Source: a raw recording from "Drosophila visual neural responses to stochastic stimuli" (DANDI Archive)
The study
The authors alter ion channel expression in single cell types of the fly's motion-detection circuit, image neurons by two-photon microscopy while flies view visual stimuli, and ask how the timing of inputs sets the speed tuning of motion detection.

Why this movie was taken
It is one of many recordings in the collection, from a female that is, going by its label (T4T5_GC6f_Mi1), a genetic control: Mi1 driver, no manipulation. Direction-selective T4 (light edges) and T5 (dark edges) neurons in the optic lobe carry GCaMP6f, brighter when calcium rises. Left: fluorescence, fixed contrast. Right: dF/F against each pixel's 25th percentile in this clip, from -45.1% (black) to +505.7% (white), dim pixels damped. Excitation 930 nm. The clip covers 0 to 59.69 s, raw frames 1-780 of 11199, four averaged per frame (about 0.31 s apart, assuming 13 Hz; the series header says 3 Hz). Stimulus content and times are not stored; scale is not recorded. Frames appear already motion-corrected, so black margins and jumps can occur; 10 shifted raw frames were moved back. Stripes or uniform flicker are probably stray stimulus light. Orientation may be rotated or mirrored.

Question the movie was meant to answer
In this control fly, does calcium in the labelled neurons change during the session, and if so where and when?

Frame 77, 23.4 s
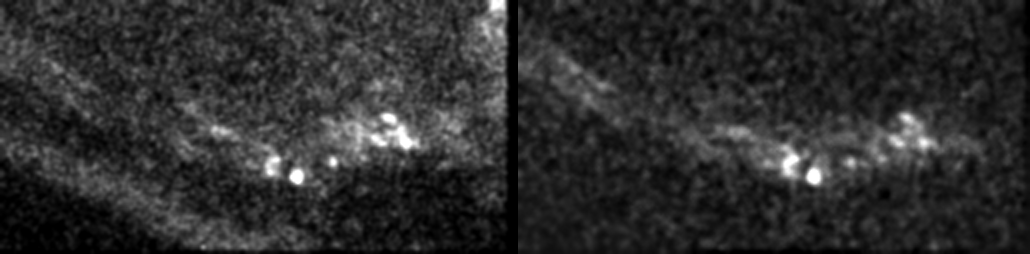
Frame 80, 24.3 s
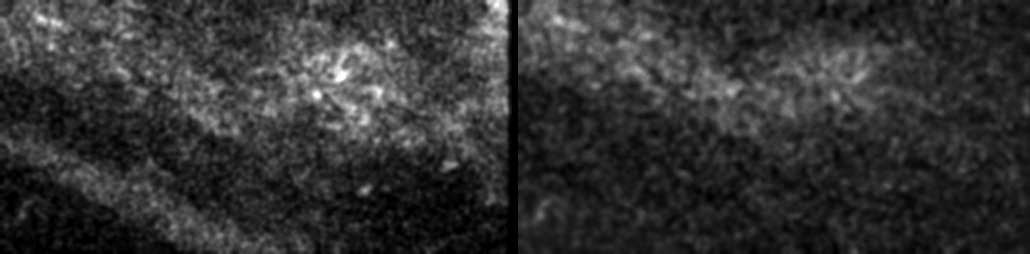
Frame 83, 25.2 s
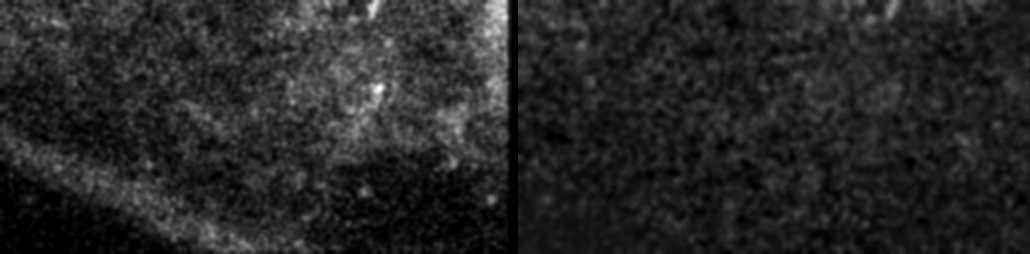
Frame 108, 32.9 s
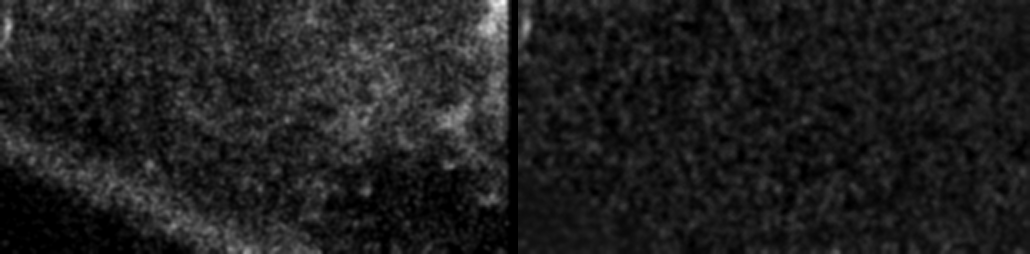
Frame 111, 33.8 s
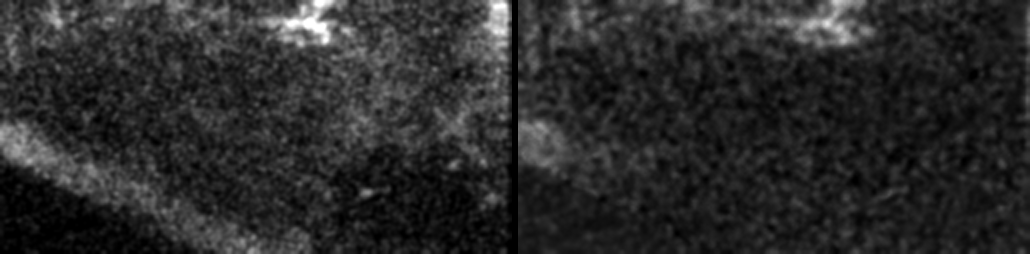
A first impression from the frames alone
The same border beads answer both dark-edge waves although the waves travel in opposite directions. Seen: the beads that open the second wave (22.8 to 23.4 s, moving away from the gap) lie at the same sites as those that close the fourth (47.7 to 49.2 s, moving toward it), and both times they rise several-fold. Known: single T4/T5 terminals prefer one direction, and opposite directions go to different lobula plate layers. Inference: if the map really is swept in opposite directions, each bead should respond strongly in only one wave. Possible reasons are two neighbouring subtypes meeting at a layer border, T5 dendrites or another structure with mixed subtypes rather than terminals, a real null-direction response to slow edges, or an edge onset or offset at this point in the map. The fourth-wave response also lasts longer (more than 1 s against about half lost in 0.3 s in the second), as if drive or the contributing cells differ.

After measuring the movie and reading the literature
Same fly-brain spots answer opposite dark-edge sweeps
In one fly, three tiny spots lit up strongly when a dark edge apparently swept one way and again when one swept back, as did much of the nearby dark-responsive tissue, which may mean that differently tuned motion cells are packed there too closely to separate, though the cause is untested.

Why the beads respond twice is untested. The clip has no stimulus log, no anatomical marker and only one dark wave per direction, and 0 of 5 other movies show coinciding dark maps.

What is seen: 3 of 3 beads on the border of the dark gap light in 2 of 2 dark waves, in one fly. Their spacing agrees to under one display pixel in frames 76 and 156, though other frames vary by up to 3-4 px. Each rises about four- to six-fold. All three are partly clipped by the display, so equal height is not shown. Bead C favours wave 4, and summed over time all three do (indices -0.15, -0.23, -0.50).

The reversal of direction is well supported. Peak times across the field anticorrelate between the dark waves (r=-0.95) and the light waves (-0.92), and correlate at +0.91 within a direction. Bead order also reverses, by one frame. Background light fits light edges in waves 1 and 3 and dark edges in 2 and 4.

The beads are not alone. The dark-wave maps correlate at 0.60-0.72, whichever measure is used, while same-direction light/dark maps correlate at 0.22 or less. A broad OFF region averages 226 and 276 in the two dark waves, and the lower-left strip 146 and 152 in the light waves. T4 and T5 terminals of one direction share a lobula plate layer, which would predict the reverse. I therefore favour mixed subtypes within the focal volume, perhaps T5 dendrites in or beside the lobula (about 45%). Crowded dendrites are a recognised obstacle for T4.

Several measurements go against this. An ON bead 7 px from B fires in waves 1 and 5, weakly in 3. OFF-only pixels are not less directional than others here, and in another fly they are strongly directional. ON and OFF preferences correlate at +0.36 where both respond, and the dark maps also agree at 0.53 outside the supposed lobula. An unresolved layer border (about 30%) thus stays a serious rival.

The beads' longer fourth-wave response, 5-6 frames at half height against a field median of 3, occurs where the sweep ends, so a lingering edge is plausible but untested.

Four-frame averaging, smoothing and the short excerpt could not place a bead at the same site twice, but they limit amplitude, timing and repetition. Published terminals average about 0.8 selectivity to edges (PMC5582866); what is left as new is three two-way sites in one control fly. The source paper could not be opened. I judge this a true observation with a probably ordinary cause.

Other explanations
1. Two oppositely tuned terminals at a lobula plate layer border, unresolved: about 30%. For: separate bands for the two light directions, by eye, in 3 of 5 other movies (other2, other4, other6), the ON bead beside B and the +0.36 preference correlation. Against: bead spacing agrees to under 1 display px in frames 76 and 156, and all three beads would need such a pair.
2. Weakly directional T5 signal, or a non-motion OFF response at the map's end (edge offset or stationary edge): about 20%. For: beads are first in wave 2 and last in wave 4, with 5-6 frame half-widths there against a field median of 3. Against: two-way responses extend well away from the beads, and published terminals average about 0.8 selectivity to edges.
3. The edges did not reverse: under 3% (peak-time r=-0.95; bead order). Axis and speed unknown.
4. Artefact: about 3%. Lateral motion is too small and stray light is not bead-shaped. Averaging four raw frames (0.31 s), smoothing and clipping cannot create a bead at the same site twice, but clipping can make unequal peaks look equal, averaging hides short timing differences, and a one-minute excerpt leaves one wave per direction. Axial motion was not testable.

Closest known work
Nearest, PMC5582866 (opened): per-pixel selectivity within lobula plate layers averages about 0.8 to gratings and to ON and OFF edges. Same: edges, T4/T5 calcium, a preferred/null index. Differs: terminals assigned to layers, strongly selective. Left as new: three sites in one control fly that answer both dark sweeps, of unknown compartment.
PMC13096777 (opened): isolating one T4 subtype's signal was hard because dendrites of different subtypes lie close together. Same: the mixing problem invoked here. Differs: T4, and the passages read describe no such beads.
PMC13211874 (opened): T4/T5 terminals selected by contrast- and direction-selective edge responses; blocking C2 raises T5 null-direction responses. Differs: there a manipulation causes it.
PMC5047565 (opened): cardinal directions activate specific lobula plate sublayers; some regions are non-selective to diagonal gratings. Differs: gratings, terminals.
PMC7069908, PMC8371135 (opened): background; passages read do not describe this.

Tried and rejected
Equal peak heights: withdrawn. The dF/F panel was tried as an unclipped check, but it and the left panel both clip at all three beads.
Splitting of beads by direction: no separation in frames 76 and 156; clipping and the roughly 1 px frame shifts limit finer resolution.
Lateral motion as cause of the frame-158 dip at A and C: whole-field shift under 0.5 px; axial motion untested.
Low selectivity as a mark of polarity-pure pixels: failed.
OFF map coincidence in other flies: not found, 0 of 5.
Sharp-peak coincidence: above chance but only 18%.

